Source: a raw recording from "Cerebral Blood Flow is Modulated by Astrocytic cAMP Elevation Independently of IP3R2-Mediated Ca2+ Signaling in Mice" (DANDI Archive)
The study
Astrocytes wrap the brain's blood vessels. The authors ask whether raising astrocyte cAMP changes vessel diameter, and whether this needs calcium release through IP3 receptor type 2. They express bPAC, a bacterial enzyme that makes cAMP under blue light, in mouse cortical astrocytes by AAV. Controls, IP3R2 knockouts, startle and whisker stimulation are comparisons.

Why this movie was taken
It is one of several recordings of astrocyte calcium in bPAC and control mice given a blue-light pulse; it was not chosen for what it shows. Male C57BL/6j bPAC mouse, 10 weeks, ketamine-xylazine anaesthesia; somatosensory cortex from above, one-photon macroscope. Left: fluorescence of a red astrocyte calcium indicator (brighter when calcium rises); vessels are dark, single cells are not resolved. Right: smoothed change from the first 14 s (mid-grey none, white brighter, black dimmer; full scale ±53.3%). Blood volume, movement and bleaching also alter brightness; no motion or bleaching correction. Excerpt of 0 to 89.4 s, 150 frames, 0.6 s apart, each averaging 3 raw frames (5 Hz). A 25 ms blue pulse is expected at about 14 s, but is not stored or clearly visible in the file. Spatial scale unknown.

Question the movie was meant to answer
Does the astrocyte calcium signal change around the light pulse, and if so when, where and in which direction?

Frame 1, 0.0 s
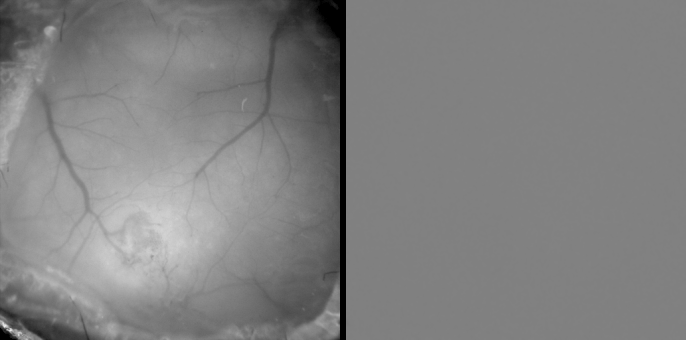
Astrocytes tile this patch of somatosensory cortex, and their endfeet ensheathe its blood vessels, placing them between neurons and blood flow. In other work, their cytosolic calcium rises largely when Gq-coupled receptors, for example those for noradrenaline, generate IP3 and open IP3R2 channels on the endoplasmic reticulum. Here bPAC lets a light pulse make cAMP directly inside the astrocytes, bypassing receptors. The test is whether that cAMP also moves calcium, which the indicator would report as a summed signal from many unresolved cells.

The astrocyte population is now at rest, before the pulse expected near 14 s: the change map is almost uniformly mid-grey, so calcium signal sits close to its own baseline average everywhere, though this says nothing about absolute calcium. Ketamine-xylazine probably helps keep spontaneous activity low. Two large surface vessels and their finer branches stand out dark because blood absorbs light and carries no indicator. The tissue is brightest around a mottled, irregular patch near the end of one vessel tree. That probably reflects stronger indicator expression, perhaps near a virus injection site, or uneven illumination, rather than high calcium. If expression is patchy, any response may be patchy too.

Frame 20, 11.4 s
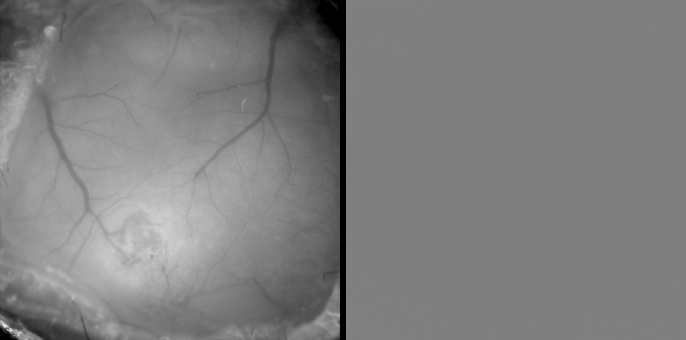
The astrocytes stay quiet through almost the whole baseline, with no calcium wave, local flare or synchronous rise large enough to see in the population signal. The change map remains flat mid-grey across parenchyma and vessels alike. Because these seconds define the baseline, their average must be near zero, but a transient or spreading event would still have stood out, so the flatness is informative. At most there is a very faint, field-wide drift towards dimmer, which fits slow indicator bleaching better than a calcium fall. Small events in single processes or endfeet could still be occurring, averaged away among unresolved cells.

The surface vessels keep the same course and apparent width, so there is no obvious vascular or movement disturbance either. With bPAC still unstimulated, this gives a stable reference against which any change after about 14 s can be judged.

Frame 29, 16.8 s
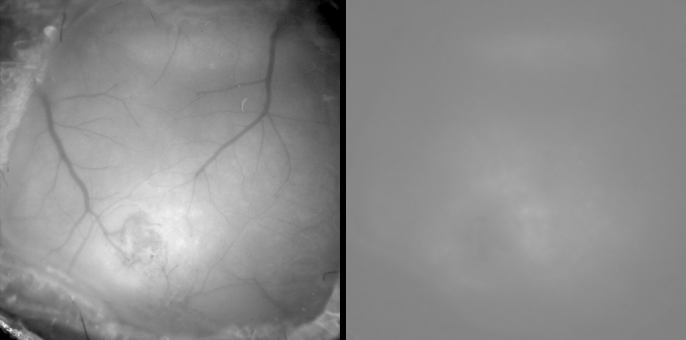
The astrocyte population has now begun a calcium rise, about 1 to 2 s after the expected pulse. The signal is flat through 15.0 s, barely lifts at 15.6 s, and by 16.8 s is clearly brighter across the window, about 15% above baseline in the strongest area. The rise is strongest in parenchyma beside the mottled patch and about half as large within the patch. It emerges broadly rather than as a travelling front, suggesting many astrocytes were recruited nearly together. The uneven strength may reflect indicator or bPAC expression, or light delivery. A faint straight-edged strip far from the patch also brightens, but recordings of other bPAC mice show one at the same place in the field, so it is probably optical rather than a separate astrocyte territory.

A 25 ms flash could not itself produce this delayed, growing signal. The lag fits cAMP accumulating and then engaging calcium release. In other cells cAMP, through PKA or directly, sensitises IP3R2 to IP3 but does not open IP3 receptors alone (PMC5471599), so some resting IP3 would be needed; this movie cannot identify the route. Light-evoked arousal with noradrenaline release remains possible, though less likely under anaesthesia. Vessels keep their course and apparent width, and the map does not trace them, so movement or blood volume is a poor explanation.

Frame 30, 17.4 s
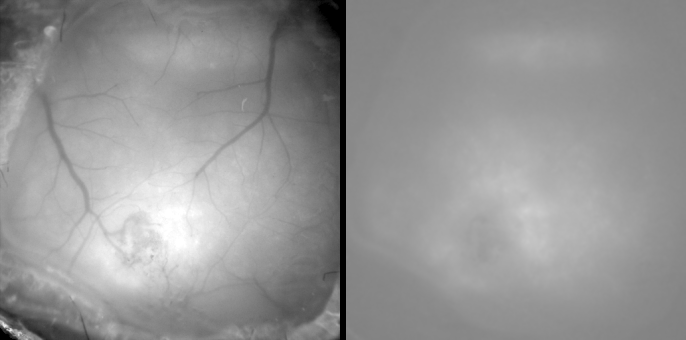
The astrocytes' calcium rise is steepening: within 0.6 s the change from baseline grows about 1.7-fold in the strongest area, from roughly 17 to 29%, and the rise is now also plain in the raw fluorescence. The same regions intensify in place, with parenchyma arching around the mottled patch leading and weaker tissue farther away rising with it. A single calcium wave passed from cell to cell would instead show an advancing edge, so many astrocytes are probably responding in parallel to a shared trigger. The acceleration fits regenerative store release, since calcium itself promotes IP3 receptor opening, but it could also reflect more cells joining.

The mottled patch is rising too, but remains about half as bright in the change map as its strongest neighbours. Because the map shows change relative to baseline, higher indicator expression alone should not set this pattern; sparse responsive astrocytes, absorbing blood or non-responding background fluorescence could weaken the patch. Surface vessels keep their apparent width, so any vascular response is not yet visible.

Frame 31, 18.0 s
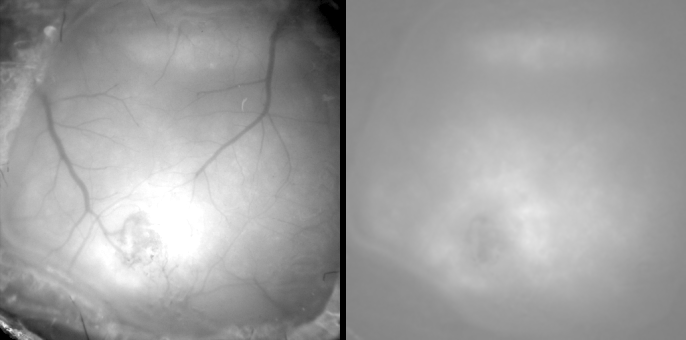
The astrocytes are still driving calcium upward, with no sign of a plateau: in 0.6 s the strongest area, beside the mottled patch, climbs from very roughly 30% to 40% above baseline. The tissue arching around the patch brightens with it, while weaker tissue farther away also rises. The peaks hold their places, which continues to favour parallel activation over a wave passed from cell to cell. Release from internal stores is probably outpacing SERCA reuptake and export across the plasma membrane, though the indicator's own kinetics also shape the slope.

The mottled patch keeps rising, to about 21%, half the level of its strongest neighbours, and it runs slightly behind them, by a fraction of a second. A smaller trigger per cell would both weaken and delay a response. Thin dark, vessel-like lines within the patch fit blood or unresponsive tissue diluting the signal, which would weaken it without delaying it. Scattered light may blur the response outward, so its faint margins need not mark responding cells. The surface vessels show no clear change in width.

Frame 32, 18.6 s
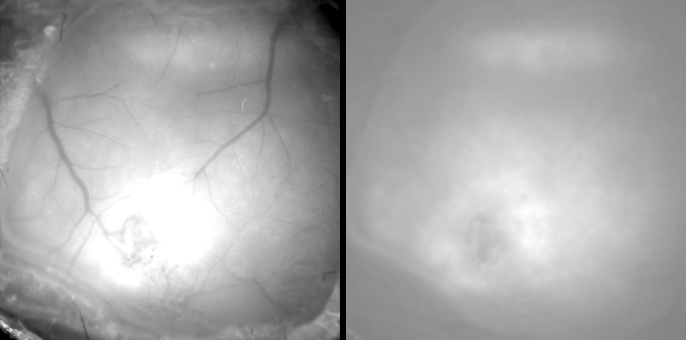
The astrocytes' calcium is still climbing, about 4 to 5 s after the expected pulse, but no longer accelerating: the strongest area beside the mottled patch gains roughly another 10 percentage points, to about 50% above baseline, slightly less than in the step before. A steady climb suggests that calcium release still exceeds clearance without being further amplified, though indicator kinetics could also blunt the slope. This area now nears the top of the map's scale, so a later plateau there could be a display limit.

The surrounding parenchyma brightens as well, with its peaks in place. The white zone expanding in the raw view is therefore better explained by more tissue passing the display ceiling than by a travelling wave. The mottled patch rises less, so the curved, vessel-like line within it stands out more; blood or unresponsive tissue there probably dilutes the astrocyte signal. The large surface vessels show no clear change in width.

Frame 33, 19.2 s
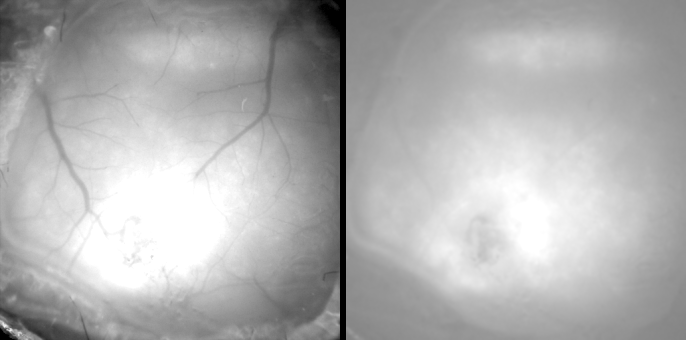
The astrocytes around the mottled patch are still raising their calcium, about 5 s after the expected pulse. The strongest area now passes the map's ceiling of about 53% above baseline, so its true height and any plateau there can no longer be read. The parenchyma around it, still within scale, gains about 6 points, as does the patch itself, which reaches about 34%. Release therefore still outpaces clearance in this population.

Tissue farther from the patch keeps climbing as well, by roughly 5 points in this step, although its response is weaker. The whole window therefore still shares one rising phase. Nearly everywhere the steps are a little smaller than before, which suggests that release is starting to slow, or that clearance is catching up, across the population rather than in one region.

The vessel-like lines at the patch fade in the raw view because surrounding fluorescence reaches the display ceiling, which is not evidence of constriction. The large vessels show no clear width change.

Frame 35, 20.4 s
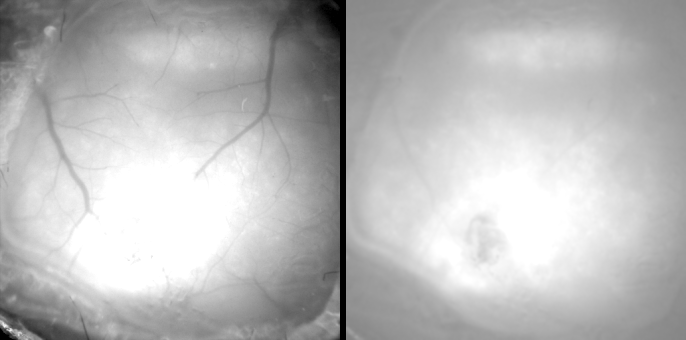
The astrocytes around the mottled patch are still accumulating calcium, about 6 s after the expected pulse. More parenchyma there passes the map's 53% ceiling, and a second focus on the patch's opposite side now approaches or reaches it. That focus was already elevated, so it is probably a weaker or slower part of the same response catching up rather than a place the calcium has travelled to. Tissue farther out keeps brightening, though scattered light may contribute.

Where the map can still be read, the climb is flattening: most regions gain only about 2 points over the last 0.6 s, against 5 to 8 at the steepest, while the second focus still gains about 3. Release and clearance are therefore nearing balance across the window, slightly later on the far side of the patch.

The course of a large surface vessel now shows faintly in the change map as a thin line rising less than its surroundings. Blood overlying the responding astrocytes would do this by diluting their signal. No width change is visible in the raw view, so dilation is not needed to explain it.

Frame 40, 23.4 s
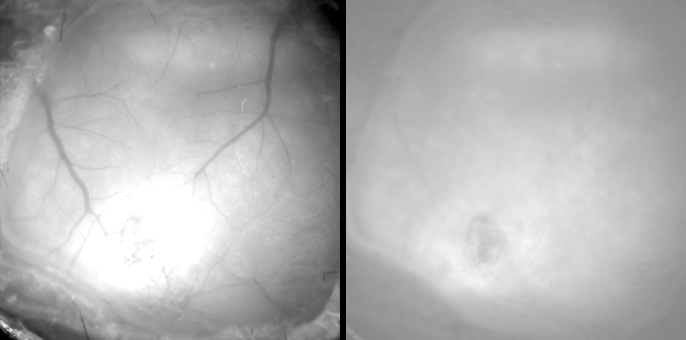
The astrocyte population has passed its calcium peak and is now clearing calcium faster than it enters the cytosol. The turn comes about 7 s after the expected pulse: the area above the map's ceiling is largest at 21.0 s, shrinks from 21.6 s, and is almost gone by 22.8 s. Most of the surrounding parenchyma now sits very roughly 30 to 40% above baseline, still well elevated. Tissue farther away falls too, so decline is widespread, while tissue flanking the mottled patch stays highest. The focus on the patch's far side, which rose late, also fades late.

SERCA and plasma-membrane pumps probably now outpace release as stores run down or IP3 receptors inactivate. In neurons, the cAMP-gated current after a brief bPAC flash peaks within about 1 s and takes about 10 s to halve (PMC8522238), so cAMP here may still have been well above rest at the turn. Bleaching is too slow for this drop, though increased blood absorption could contribute. Vessels re-emerge as fluorescence leaves saturation, without clear dilation.

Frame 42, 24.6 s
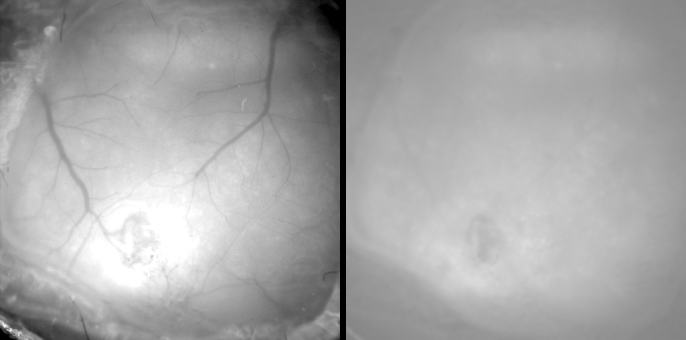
The astrocytes are clearing calcium steadily, about 10 s after the expected pulse. In 1.2 s, most parenchyma around the mottled patch falls from very roughly 35 to 40% to nearer 25 to 30% above baseline, about half the speed of the steepest rise. A slower fall is what pumps working against residual release would give, though indicator unbinding also limits it.

The decline happens in place, with no retreating edge. The strongly responding tissue loses more than the weakly responding patch, so contrast between them shrinks; pumps that work faster at higher calcium would do this without any regional difference in machinery. Small spots flanking the patch remain highest, and tissue farther away fades alongside.

The bright core contracts in the raw view as tissue drops below the display ceiling, exposing the patch's curved vessel again. The large vessels show no clear width change, so added blood absorption remains possible but unsupported.

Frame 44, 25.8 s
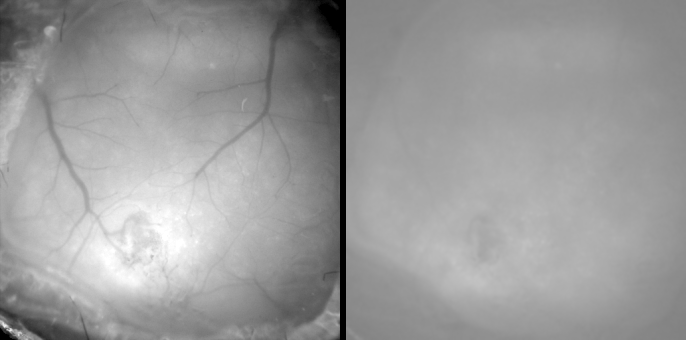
The astrocytes keep clearing calcium, now about 12 s after the expected pulse, and the population has lost more than half of its peak signal. Most parenchyma around the mottled patch drops from very roughly 25 to 32% to nearer 17 to 22% above baseline, evenly over both 0.6 s steps. Weaker tissue farther away fades with it, still without a moving edge, and the spots flanking the patch are now only slightly above their surroundings.

The fall is nearly as large as over the previous 1.2 s, although the signal started lower. Pumps that simply slow as calcium drops towards its pre-pulse level should give a clearly flattening decay, so that explanation in my last note is incomplete. Residual release is probably also switching off, through store depletion, IP3 receptor inactivation or a fading upstream signal; alternatively the signal is relaxing towards a level below its pre-pulse average. Greater blood absorption could add to the loss, but the large surface vessels show no clear widening.

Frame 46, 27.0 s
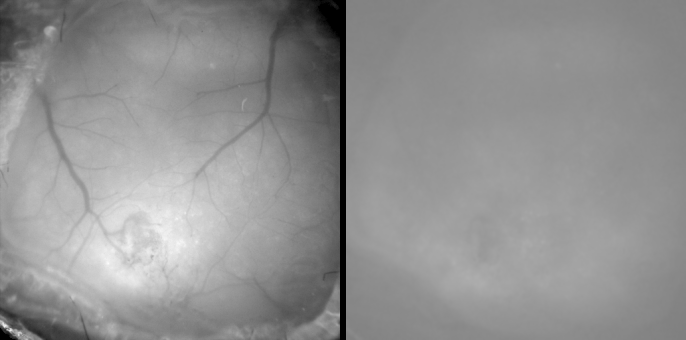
The astrocytes are bringing calcium close to its pre-pulse level, about 13 s after the expected flash. Most parenchyma around the mottled patch falls from very roughly 17 to 22% to nearer 10 to 15% above baseline. The patch itself is fading as a weak spot, because its strongly responding neighbours have lost more.

This drop is smaller than the one over the previous 1.2 s, by about a fifth where the response was strongest, so the decay is starting to flatten there, as expected once release has largely stopped and pumps work on a shrinking load. A residual elevation remains, now widest on the far flank of the patch rather than in the area that peaked highest, and could reflect slow clearance, lingering release or slow indicator unbinding. Nothing yet shows whether calcium will settle at baseline or undershoot it. The large surface vessels show no clear width change.

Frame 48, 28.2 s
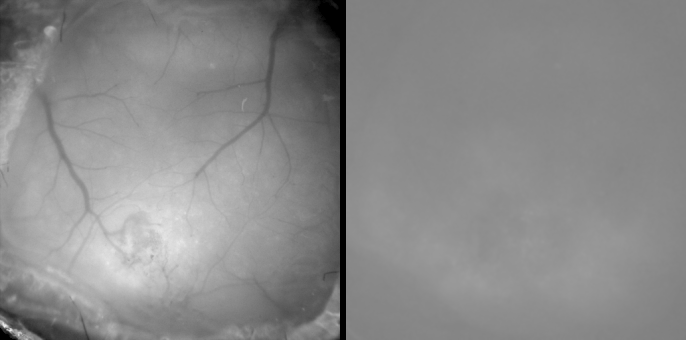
The astrocytes are still clearing calcium, but more slowly: over this 1.2 s, parenchyma around the mottled patch falls from very roughly 10 to 15% to nearer 5 to 9% above its pre-pulse average, a smaller loss than in either of the two preceding intervals. That strengthens the earlier hint that the decay is flattening, as expected if release has largely ended and SERCA and plasma-membrane pumps are removing a shrinking remainder. Slow unbinding from the indicator would give a similar tail.

Tissue on the side away from the patch is now only about 3% above baseline, and the patch barely stands out as a weak spot. The whole population is converging on its resting level, but not in order of response size: the highest remaining signal lies along the far flank of the patch, including tissue that rose only moderately, rather than where the peak was highest. Clearance or the end of release is therefore probably slower on that side. Bleaching could make the return look slightly more complete than it is. The large surface vessels still show no clear width change.

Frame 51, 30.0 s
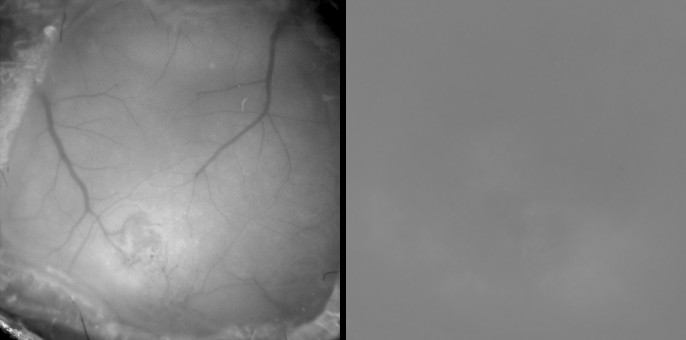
The astrocytes have brought calcium almost back to its pre-pulse level, about 16 s after the expected flash. Parenchyma around the mottled patch falls from very roughly 5 to 9% to nearer 1 to 4% above baseline. This takes 1.8 s, so clearance has slowed again, which supports pumps finishing off a small remainder with little release left to oppose them.

The return is uneven. Distant cortex on one side is already at or about 1% below baseline, and the area that peaked highest is only about 1% above it. The last elevation, about 4%, lies in flanking parenchyma beyond the patch, which had risen only moderately. A larger load to remove cannot explain that order; longer-lasting release or slower pumps on that side could, as could regional differences in blood absorption.

The slight negative signal in distant tissue is too small to separate a calcium undershoot from bleaching or extra blood absorption. The large surface vessels show no clear width change.

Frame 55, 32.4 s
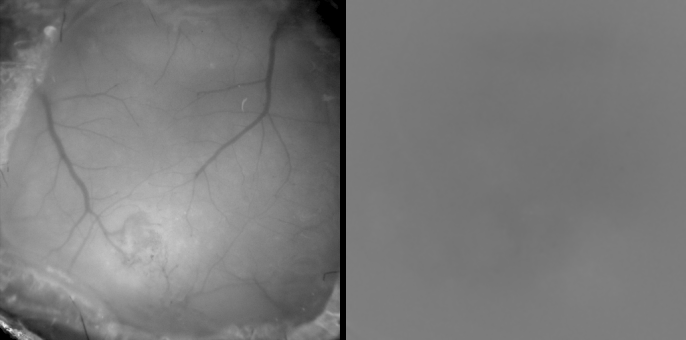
The astrocyte signal has now crossed its pre-pulse level and dipped below it across almost all of the cortex, about 18 s after the expected flash. Over 2.4 s the parenchyma around the mottled patch loses very roughly another 5 to 6 percentage points. The area that had peaked highest is now among the lowest, about 5% below baseline, with distant cortex similar and the patch itself about 4% below. Only flanking tissue beyond the patch on one side is still near baseline, and it had risen only moderately, so the last to come down are not the strongest responders.

This strengthens the hint of an undershoot in my last note, since the fall is smooth and faster than the faint drift before the pulse. Calcium could truly drop below rest if pumps remain stimulated after release ends, with emptied stores refilling. More blood in the cortex would also absorb light and dim the signal, and bleaching adds some loss. The large surface vessels show no clear widening, but dilation of unresolved vessels cannot be excluded.

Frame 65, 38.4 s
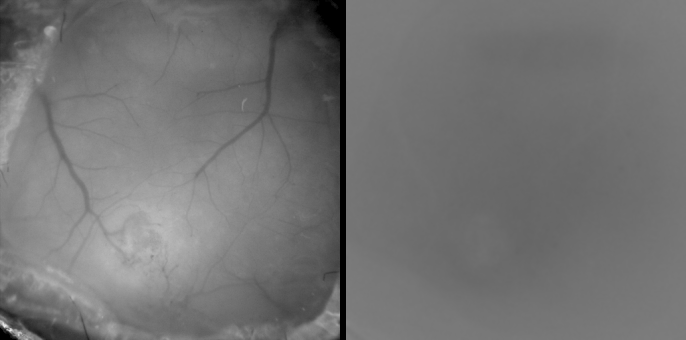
The astrocyte signal keeps sinking below its pre-pulse level, but the fall is slowing, with most of it done by about 36.6 s. Much of the parenchyma around the mottled patch is now very roughly 7 to 10% below baseline, lowest where the rise had been strongest. The flanking tissue that came down last has now dipped too, by about 5%.

The patch has reversed its contrast: it rose less than the tissue around it and now dips less, so it appears as a slightly brighter spot. Across the window the dip mirrors the earlier rise, deepest in the strongest responders. That fits calcium falling below rest, perhaps because stimulated pumps and refilling stores outlast release. Uniform bleaching would not make this pattern, although faster bleaching of brightly lit, calcium-bound indicator might. Blood volume rising most around the strongest responders also could. The large surface vessels show as faint lines that dim slightly less than their surroundings, just as they had brightened slightly less, which fits dilution by blood; their width does not change, giving no evidence that dilation of large vessels drives the dip.

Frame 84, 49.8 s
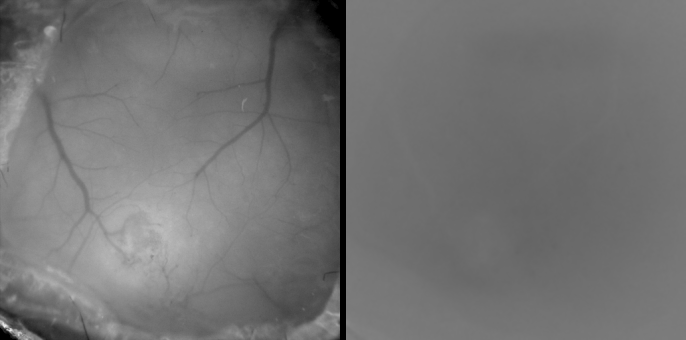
The astrocyte signal has stopped falling and now holds below its pre-pulse level, about 24 to 36 s after the expected flash. It reaches its lowest at about 44 to 47 s, roughly 11% below baseline where the rise had been strongest and 7 to 10% in the rest of the parenchyma around the mottled patch, and then barely changes, with no second calcium rise. A plateau this long could mean that calcium entry and removal have balanced at a lower level, perhaps while stores refill or pumps remain stimulated. It could also be a slow calcium recovery hidden by bleaching, or a lasting increase in blood absorption.

The patch keeps its contrast, still about 1.5 points above the tissue around it, and the dip still follows the map of the earlier rise closely. Whatever lowers the signal is therefore still tied to where the astrocytes responded. The flanking tissue that returned last has sunk a little further. The large surface vessels keep their apparent width, so resolved dilation does not explain the sustained dip.

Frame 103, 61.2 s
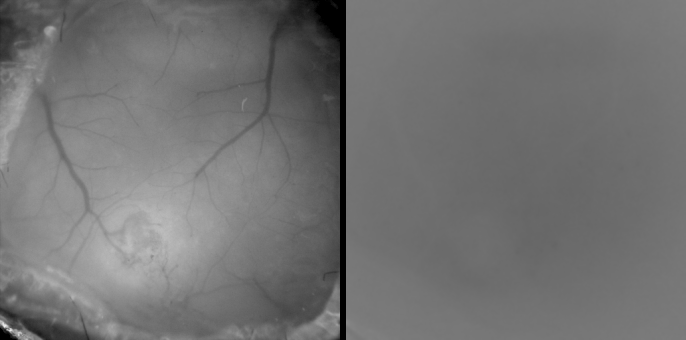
The astrocyte population shows no new calcium event. About 36 to 47 s after the expected flash, its signal still sits below the pre-pulse level, by very roughly 7 to 10% around the mottled patch. Any cAMP still present is therefore not driving a second release large enough to see, either because it has been broken down by phosphodiesterases or because stores or IP3 receptors have not recovered.

The deepest dip has begun to ease slightly: the area that had risen most recovers by a little under 1 point, and the patch's faint contrast with its neighbours shrinks a little. Tissue at the margins does not recover. A small return of calcium towards rest in the strongest responders, partly masked by bleaching everywhere, would give this. So would extra blood slowly leaving the region. The dip still follows the earlier response, so uniform bleaching is not enough to explain it. The large surface vessels show no clear width change, though unresolved vessels could still contribute.

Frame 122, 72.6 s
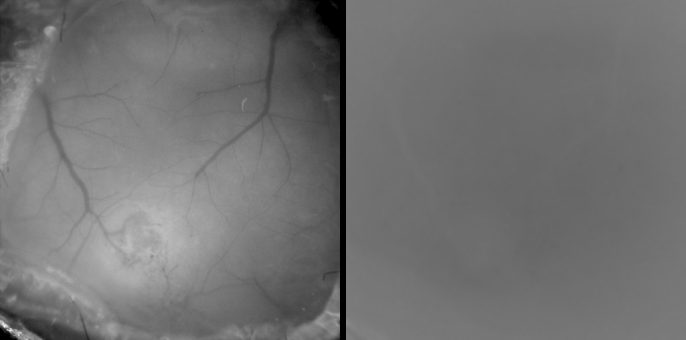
The astrocytes remain in the same low, quiet state about 47 to 59 s after the expected flash. Their signal holds very roughly 7 to 10% below the pre-pulse level around the mottled patch, with no second release and almost no further recovery. The patch stays only faintly brighter than its neighbours.

The courses of both large surface vessel trees can be traced in the change map, as thin lines that have dimmed by about a tenth less than the parenchyma beside them. The same vessels had earlier brightened by slightly less than their surroundings. A vessel that changes less in both directions is what blood does when it dilutes the signal of the tissue around it, because light unrelated to the indicator makes up more of the signal there. Similar lines appear late in a control mouse that had no calcium rise, so they are not evidence of constriction. With no clear width change in the raw view, nothing supports lasting dilation or constriction of these large vessels as the cause of the dip.

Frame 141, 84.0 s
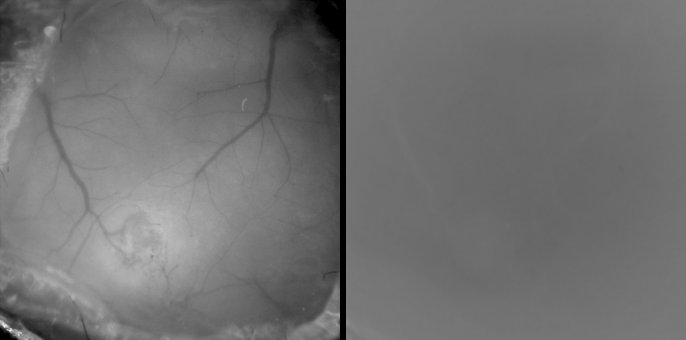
The astrocytes stay quiet about 59 to 70 s after the expected flash, with no second calcium rise and no clear recovery. The signal remains very roughly 7 to 10% below its pre-pulse level, with only a few tenths of a point of further dimming. The flash was therefore followed by one population-wide transient rather than repeated release, though small events in single cells would be lost in the summed signal.

The remaining loss is broad, and is still deepest where the rise was strongest, though less sharply than before because tissue that responded weakly, including the margins, keeps dimming slowly. Two processes probably overlap: a loss tied to the earlier response, and general bleaching that gradually evens it out. The first could be calcium held below rest, extra blood in the responding cortex, or more bleaching where the indicator had been brightest. Both large vessel trees stay faintly traceable as less-dimmed lines, and their width does not clearly change, so there is still no firm evidence of constriction or dilation.

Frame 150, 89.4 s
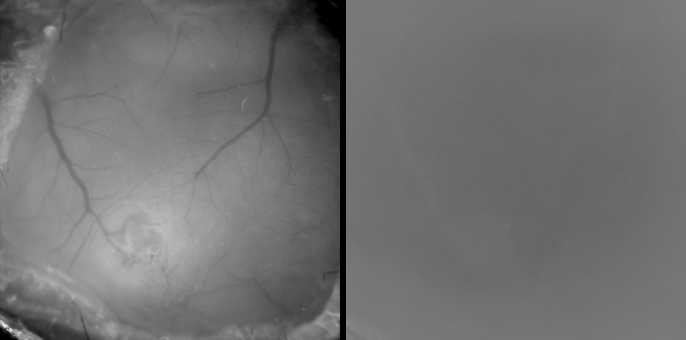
The astrocytes show no new calcium event as the excerpt ends, about 75 s after the expected flash. Their signal stays very roughly 7 to 10% below the pre-pulse level across the middle of the window, varying little between frames. The large vessels remain faintly traceable in the change map, with no clear width change.

Over the whole movie, astrocyte calcium probably rose once: starting 1 to 2 s after the expected pulse, strongest beside the mottled patch, peaking near 7 s and gone by about 18 s. That fits a brief cAMP-triggered release that ends as stores, receptors or the upstream signal give out. Linking it to bPAC, or to IP3R2, needs the control and knockout mice as groups, since the pulse is not recorded here. The lasting dimming is unexplained. It still follows the map of the earlier rise, so it is not simply uniform bleaching, but without a reference for bleaching and blood volume it cannot be read as calcium held below rest.

